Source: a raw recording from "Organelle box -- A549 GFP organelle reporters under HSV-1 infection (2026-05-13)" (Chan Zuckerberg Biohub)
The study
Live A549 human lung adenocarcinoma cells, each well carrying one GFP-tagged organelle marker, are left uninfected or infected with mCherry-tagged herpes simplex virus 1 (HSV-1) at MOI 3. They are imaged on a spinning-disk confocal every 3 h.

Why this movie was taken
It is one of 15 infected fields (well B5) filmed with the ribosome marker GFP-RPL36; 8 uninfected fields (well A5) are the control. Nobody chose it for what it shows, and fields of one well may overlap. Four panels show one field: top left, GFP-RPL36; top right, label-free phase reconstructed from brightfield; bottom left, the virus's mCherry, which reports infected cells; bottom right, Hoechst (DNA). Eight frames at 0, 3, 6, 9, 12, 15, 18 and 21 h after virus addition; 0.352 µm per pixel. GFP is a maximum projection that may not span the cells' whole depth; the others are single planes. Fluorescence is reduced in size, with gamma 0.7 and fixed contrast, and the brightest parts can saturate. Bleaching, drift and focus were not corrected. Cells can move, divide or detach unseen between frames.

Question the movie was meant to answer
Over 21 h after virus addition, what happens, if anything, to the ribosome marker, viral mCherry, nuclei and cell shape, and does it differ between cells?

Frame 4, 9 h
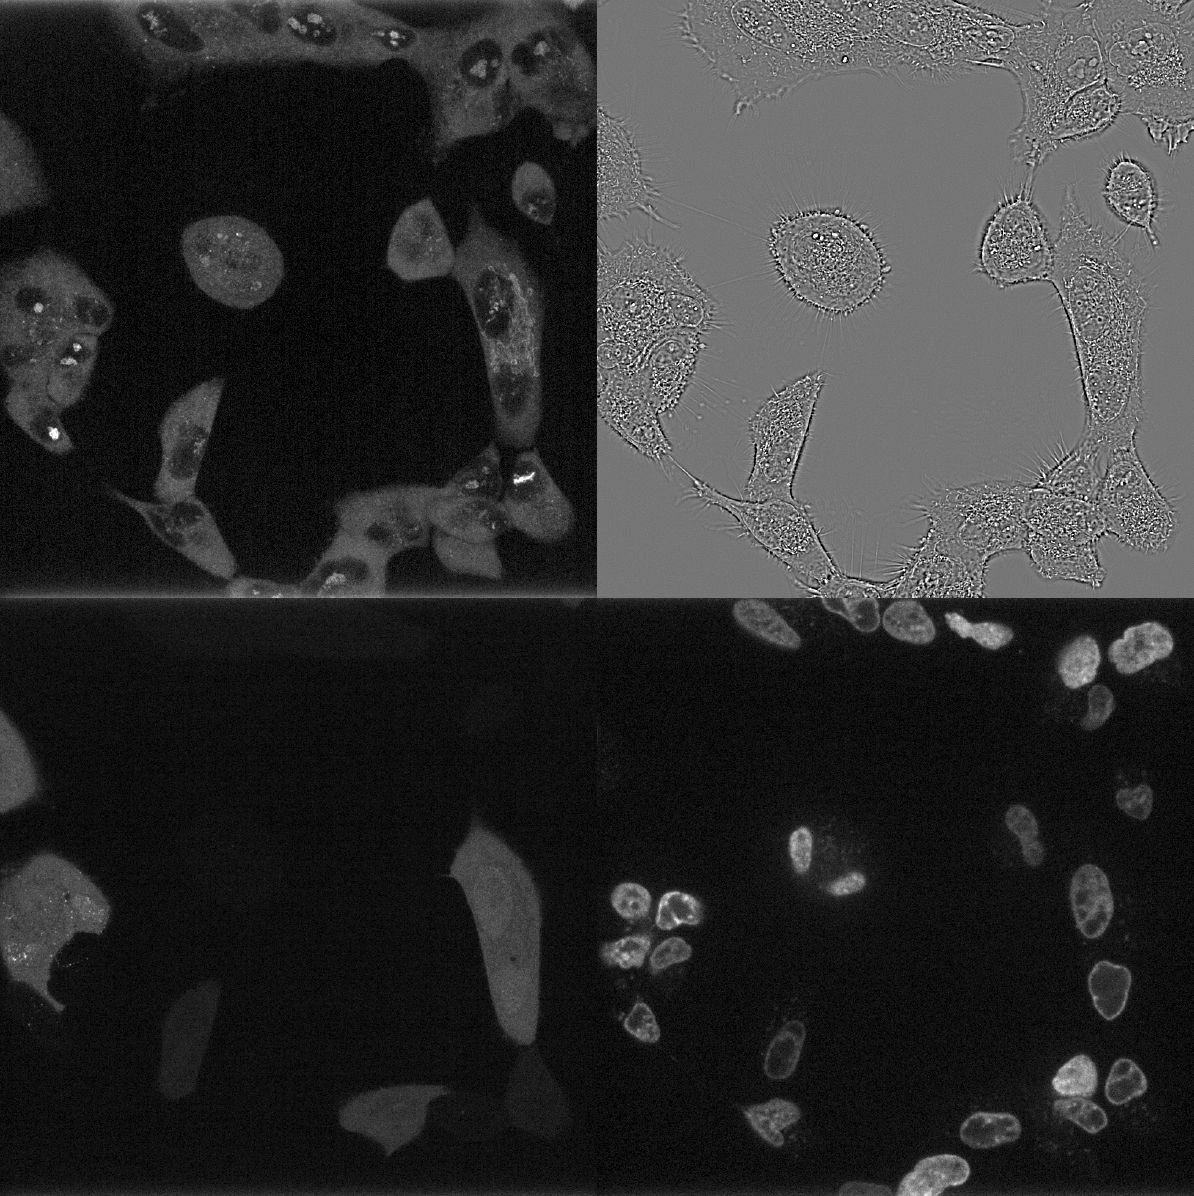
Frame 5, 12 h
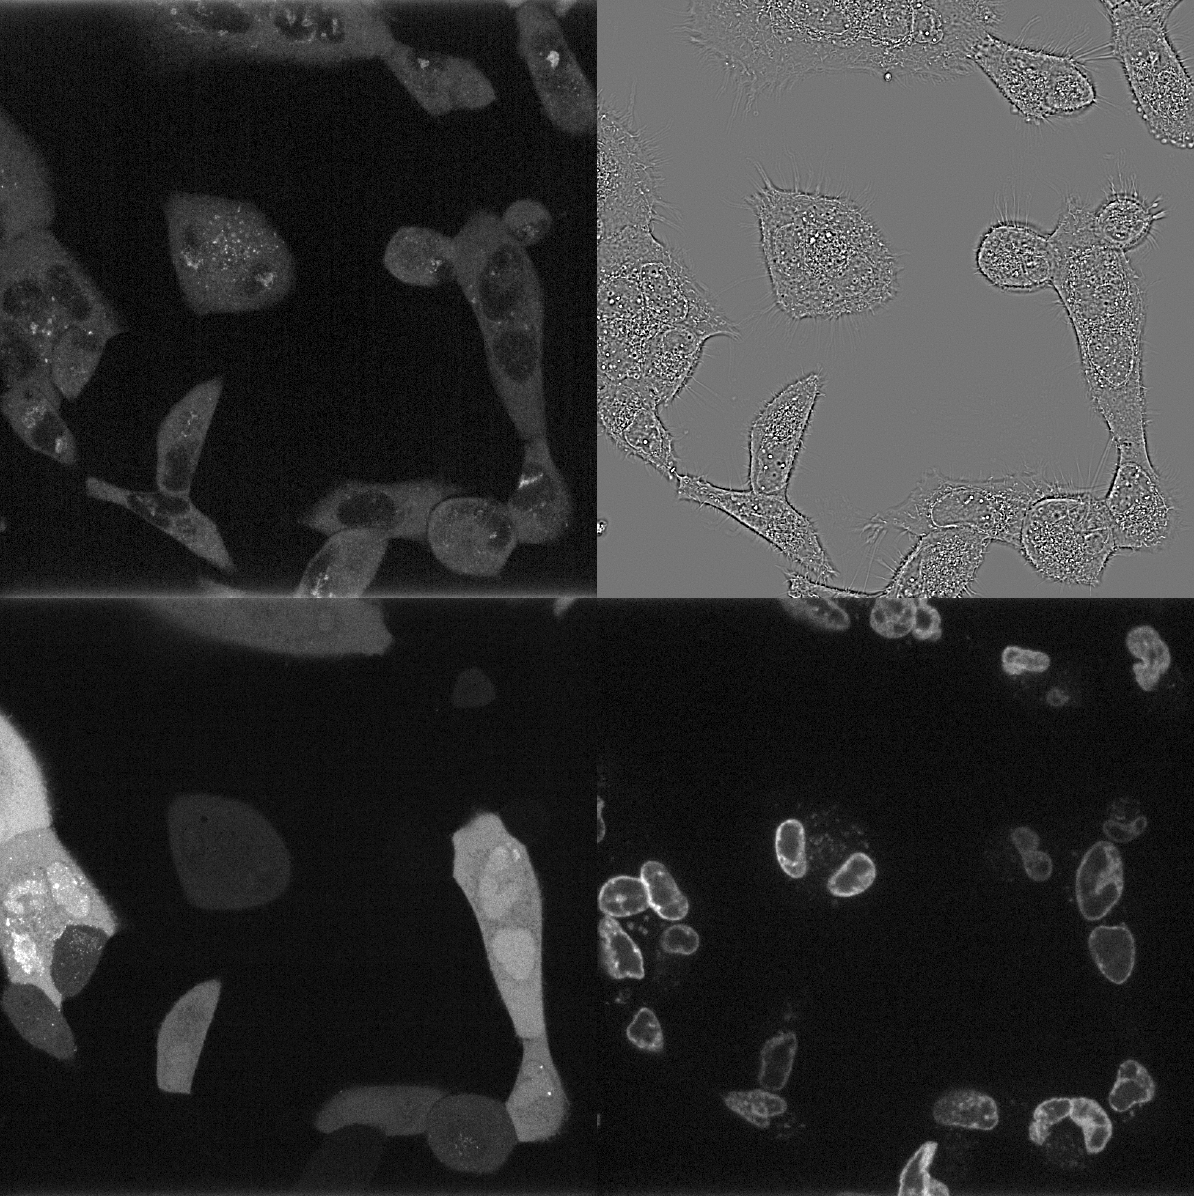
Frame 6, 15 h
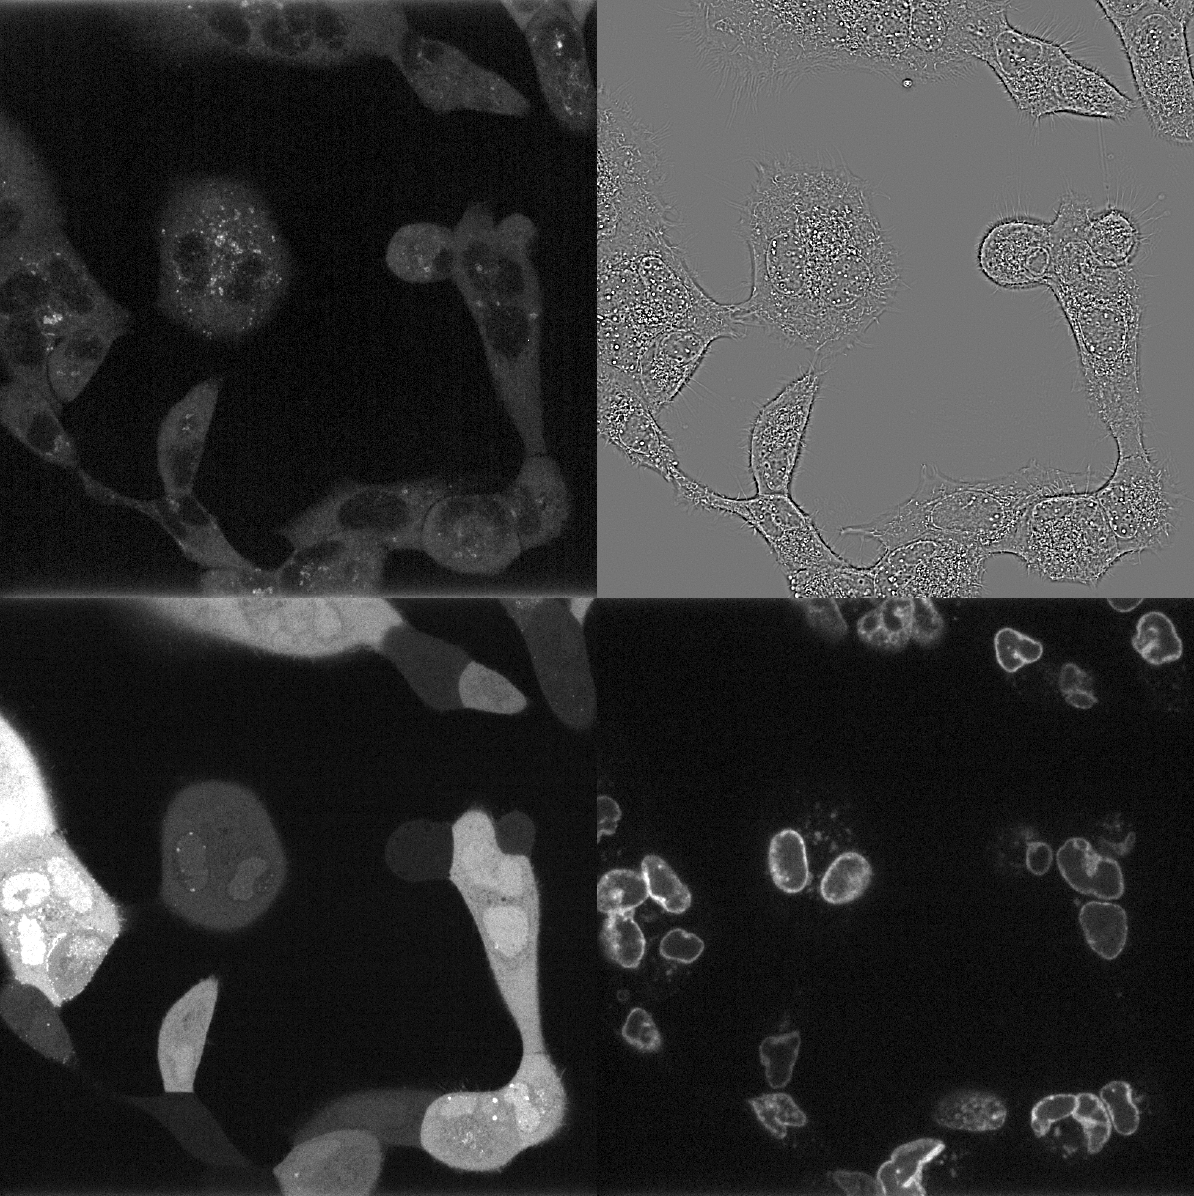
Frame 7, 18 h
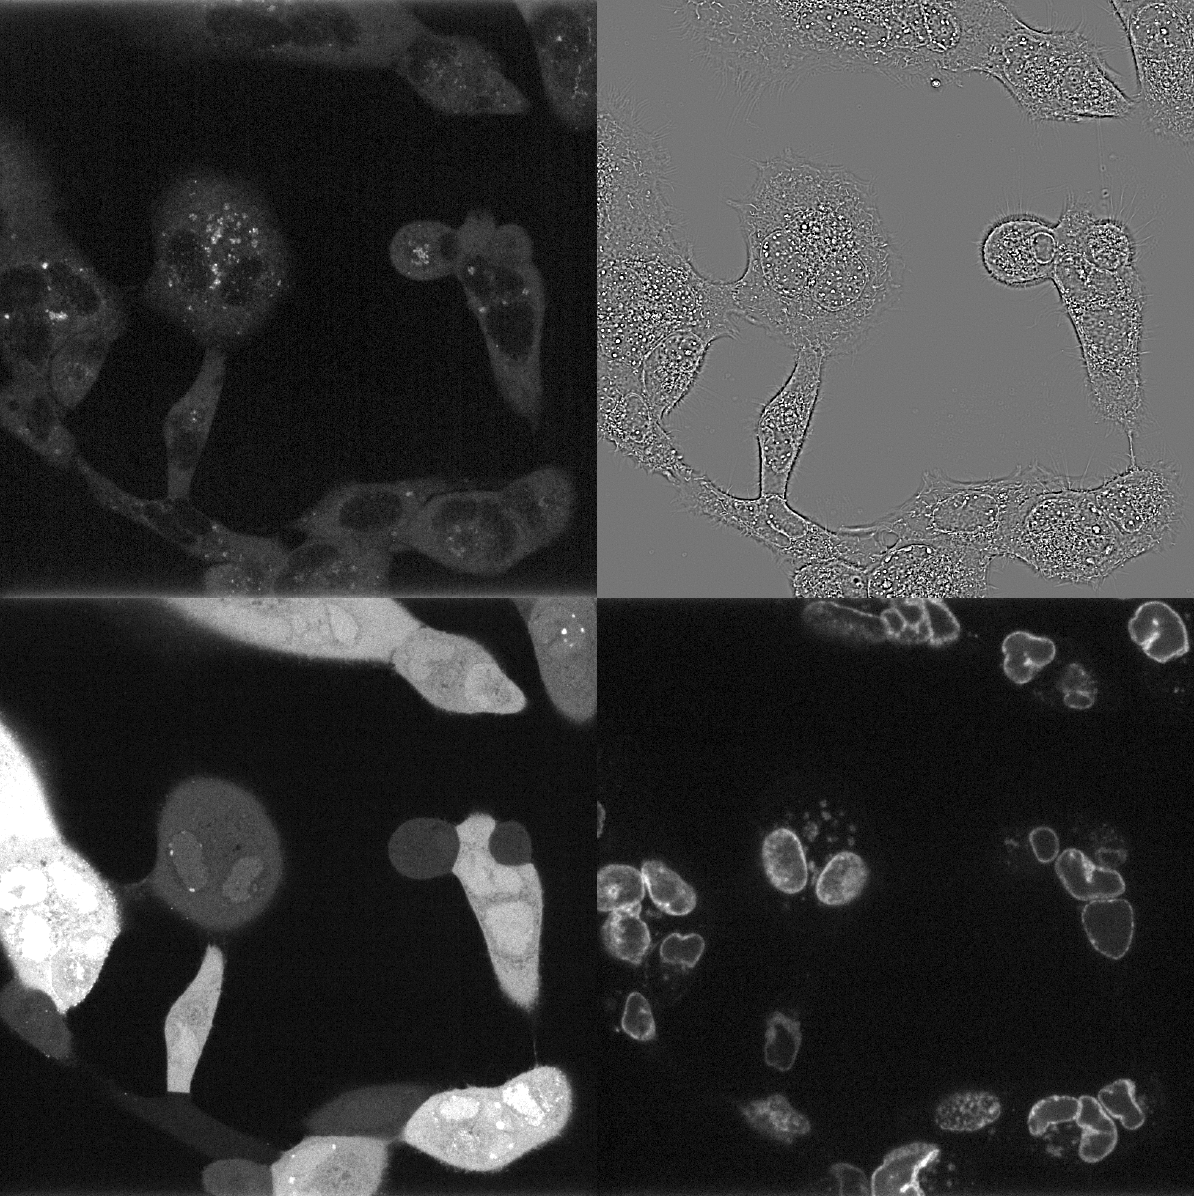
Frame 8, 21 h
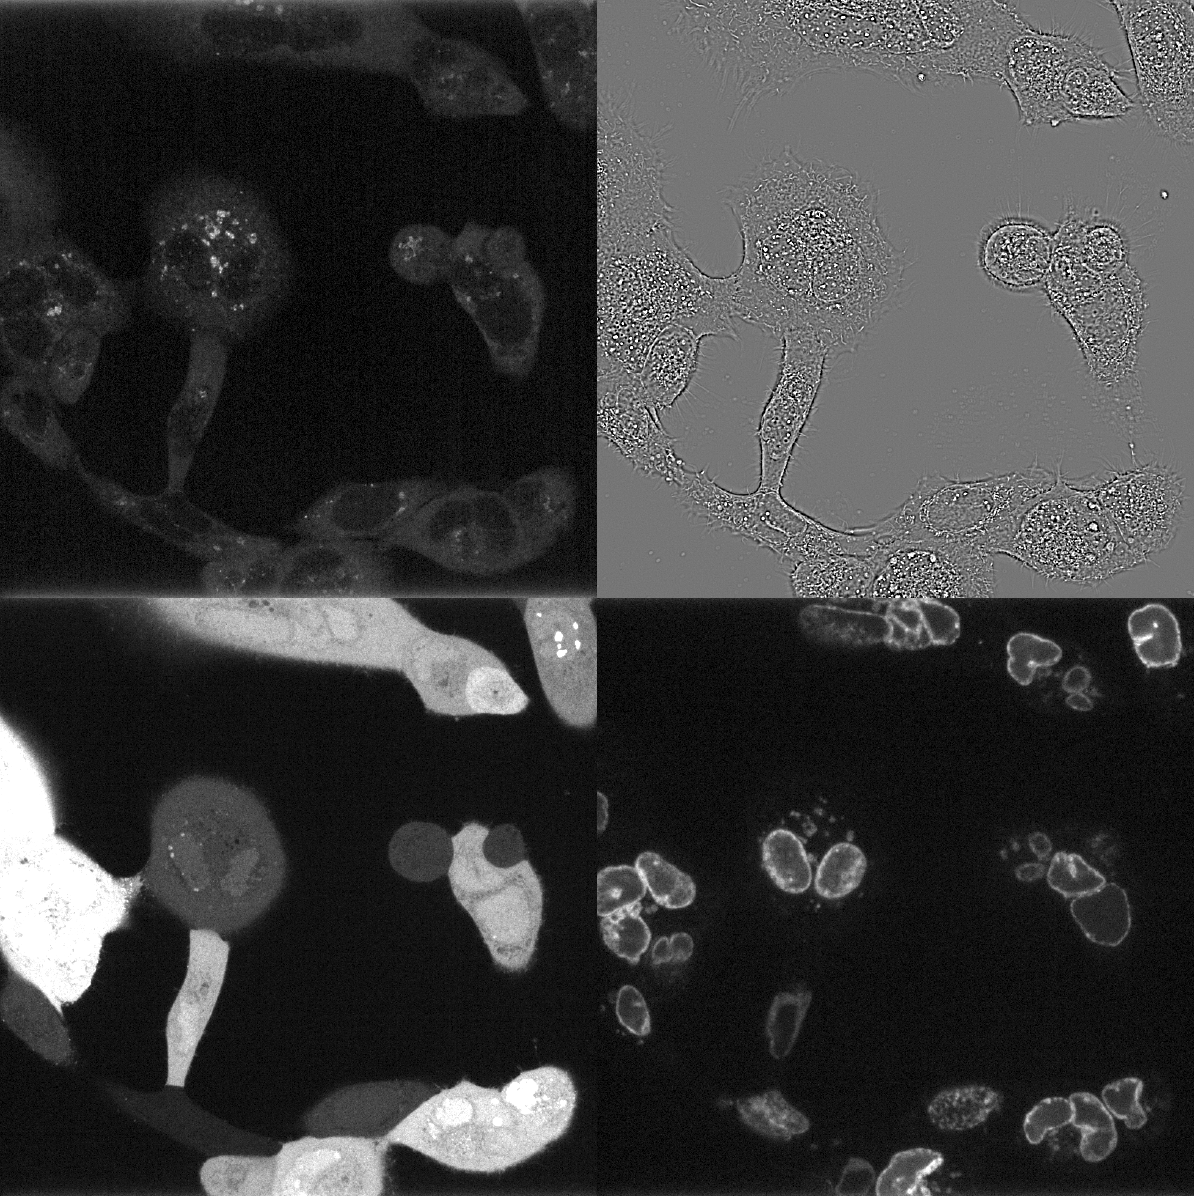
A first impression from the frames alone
Coarse GFP-RPL36 specks coincide with extranuclear Hoechst-positive bodies. Seen: as nucleolar GFP-RPL36 disappears, bright specks coarsen between the nuclei and largely match small Hoechst-positive bodies; similar specks brighten in one dim rounded cell. Uninfected flat cells carry finer specks in both signals. Inference: infection probably enlarges an existing compartment, such as lysosomes taking up ribosomes and Hoechst or DNA. Micronuclei, ribosomal-protein aggregates or broad-spectrum autofluorescence remain possible. Specks seem most prominent in low-mCherry cells, which would be interesting if degradation limits infection there.

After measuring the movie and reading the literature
Two-colour cytoplasmic specks coarsen in one infected cell
In one large herpes-infected lung cell, small specks beside the nuclei that show in both the ribosome-marker and DNA-dye channels grow larger late in infection, but some uninfected cells carry similar specks, and whether they contain ribosomes or DNA, or simply glow by themselves, is untested.

What could not be tested comes first. These movies contain no lysosome marker, no pH reporter and no untagged or unstained cells. Organelle identity, ribosome or DNA content, and infection as cause are therefore inference.

Seen: in the one cell followed over time, GFP-RPL36 specks between the nuclei go from 66 small ones at 0 h to 16 larger, brighter ones at 21 h (90th-percentile area 12 to 52 px). Their summed signal is similar at both ends but rises from 12 h, and few specks pass at 6-9 h when the cell rounds, so merging of the original specks is not shown. Match with Hoechst bodies is no better than chance by overlap at 12 h, modest at 15 h (31% of GFP-speck pixels) and clear at 18-21 h (about 60%, correlation about 0.6, peak at zero shift). A rounded cell looks similar by eye. Bleed-through and saturation are unlikely.

Repeats: at 21 h, Hoechst specks are larger and more numerous per nucleus in 4 of 4 infected fields than in 2 of 2 uninfected ones (3.3-4.2 vs 1.8-1.9). The infected fields share one well and two overlap. Median GFP-Hoechst correlation per nucleus is 0.11-0.29 infected, 0.00-0.02 uninfected. Against specificity, uninfected fields do contain two-colour specks, coarse GFP specks hardly differ (0.5-0.8 vs 0.4-0.5 per nucleus), and uninfected A5_3 regions reach the same sizes.

Could processing make it? GFP is a projection, so overlying specks can merge into apparent coarse bodies, and Hoechst is one plane, so a contracted cell brings more specks into it. This could produce part of the increase, though not the zero-shift match, and coarsening continues after the cell re-spreads.

Best guess: a pre-existing lysosome-like compartment that becomes larger and more visible (about 0.5). Autofluorescence may supply the green (about 0.45): mCherry-channel values at Hoechst specks were raised in A5_3 and three infected fields before any viral mCherry, though without a displaced control. Acid quenches GFP, and Hoechst also fluoresces in lipid, so neither ribosomes nor DNA is shown. The low-mCherry link is weak (-0.28, p=0.059 at 21 h).

The record reports no result. The nearest opened paper is PMC12204162, where HSV-1 draws ribosomal proteins into nuclear VICE domains; ribosome delivery to lysosomes is known under starvation. What is left is a descriptive cytoplasmic variant, and my searches cannot establish absence from print. The dataset's LAMP1 cells, and unstained untagged ones, would decide it.

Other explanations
1. Broad-spectrum lysosomal autofluorescence. About 0.45 that it supplies most of the green signal; compatible with lysosomes. For: uninfected cells have the specks; and the mCherry-channel maximum at Hoechst specks is 17-20 in A5_3 at 0-9 h and 19-22 in three infected fields at 0 h, before mCherry, versus 4-8 at many other time points. That hints at red emission too, but no displaced-point control was computed, and B5_11 itself reads only 8 and 4 at 0-3 h. Against: little mCherry-channel match late in the followed cell, where viral haze could hide it. Needed: untagged, unstained cells.
2. Hoechst in membranes/organelles rather than DNA. About 0.4 for the blue signal. For: Hoechst brightens in lipid. Against: dim at acidic pH (same paper).
3. Shape, focus or plane change only. About 0.25. For: one Hoechst plane, contracting cells, counts collapse when the cell rounds. Against: coarsening goes on at 15-21 h in the re-spread cell.
4. Ribosomal-protein aggregates alone. About 0.08. Would not explain Hoechst unless nucleic acid is present.
5. Micronuclei. Below 0.05: no rimmed bodies at these sites, and nuclei exclude GFP.
6. Viral assembly sites. About 0.05: no mCherry match, and specks exist in uninfected cells.
7. Bleed-through. Below 0.02.
These overlap and need not sum to 1.

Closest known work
Nearest: PMC12204162 (opened, passages): HSV-1 recruits ribosome-biogenesis factors and old and new ribosomal proteins to nuclear VICE domains in HFFs at 8 h. Same: HSV-1 and tagged ribosomal proteins redistributing. Differs: nuclear domains; the passages read do not describe cytoplasmic Hoechst-positive bodies. Left as new: only the late cytoplasmic two-colour specks, descriptive.
PMC6952998 (opened, passages): ribosomes reach lysosomes; RPS3/RPL28-Keima reporters in human cells show flux under starvation and mTOR inhibition. Differs: no infection in the passages read, pH-sensing reporter.
PMC11103720 (opened, passages): one ribophagy protocol, RPL7/RPS5 with LAMP2 staining, concanamycin A to see ribosomes accumulate in mammalian lysosomes. Differs: no virus in the passages read.
PMC7674423 (opened, passages): Hoechst fluoresces in lipid as well as DNA, pH-dependently. Differs: bacteria/liposomes.
PMC9655901, PMC4929686, PMC6401484 (abstracts only): HSV-1 and autophagy. Differ: no ribosome marker or Hoechst specks in the abstracts shown.
PMC12757066 (abstract only): starvation ribophagy. Differs: no virus.

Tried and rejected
- First whole-field GFP speck counts took in nucleoli and cell edges, and the output was truncated; replaced by tests anchored on Hoechst specks.
- First big-cell mask removed perinuclear cytoplasm; correlations were lower (0.38/0.39/0.47 at frames 6-8). The hand-drawn box gives 0.45/0.60/0.57, so the size of the match depends on the region; both exceed shifted controls.
- GFP specks as an infection marker: rejected. At 21 h they are more numerous in uninfected cells (9.9-11.2 vs 2.3-3.6 per nucleus), partly because the threshold is absolute and diffuse GFP is brighter.
- "No net gain" in speck signal, my first wording: withdrawn; true from 0 to 21 h, but the sum rises from 12 h.
- "GFP enriched as strongly in uninfected cells": true at detected Hoechst specks, but a typical uninfected nucleus has almost none nearby (median Hoechst-speck fraction 0-0.0024 vs 0.021-0.034).
- Low-mCherry link: negative in 4 of 4 fields but weak; partial correlation given diffuse GFP -0.15/-0.27/-0.28 at 15/18/21 h. Nuclei sharing a syncytium are not independent, so p values are optimistic.
- mCherry blobs in the B5_6 syncytium: mostly separate from GFP specks by eye.
- Not run: displaced-point control for the mCherry channel, cell-by-cell scoring, per-cell tracking in other fields (call budget).

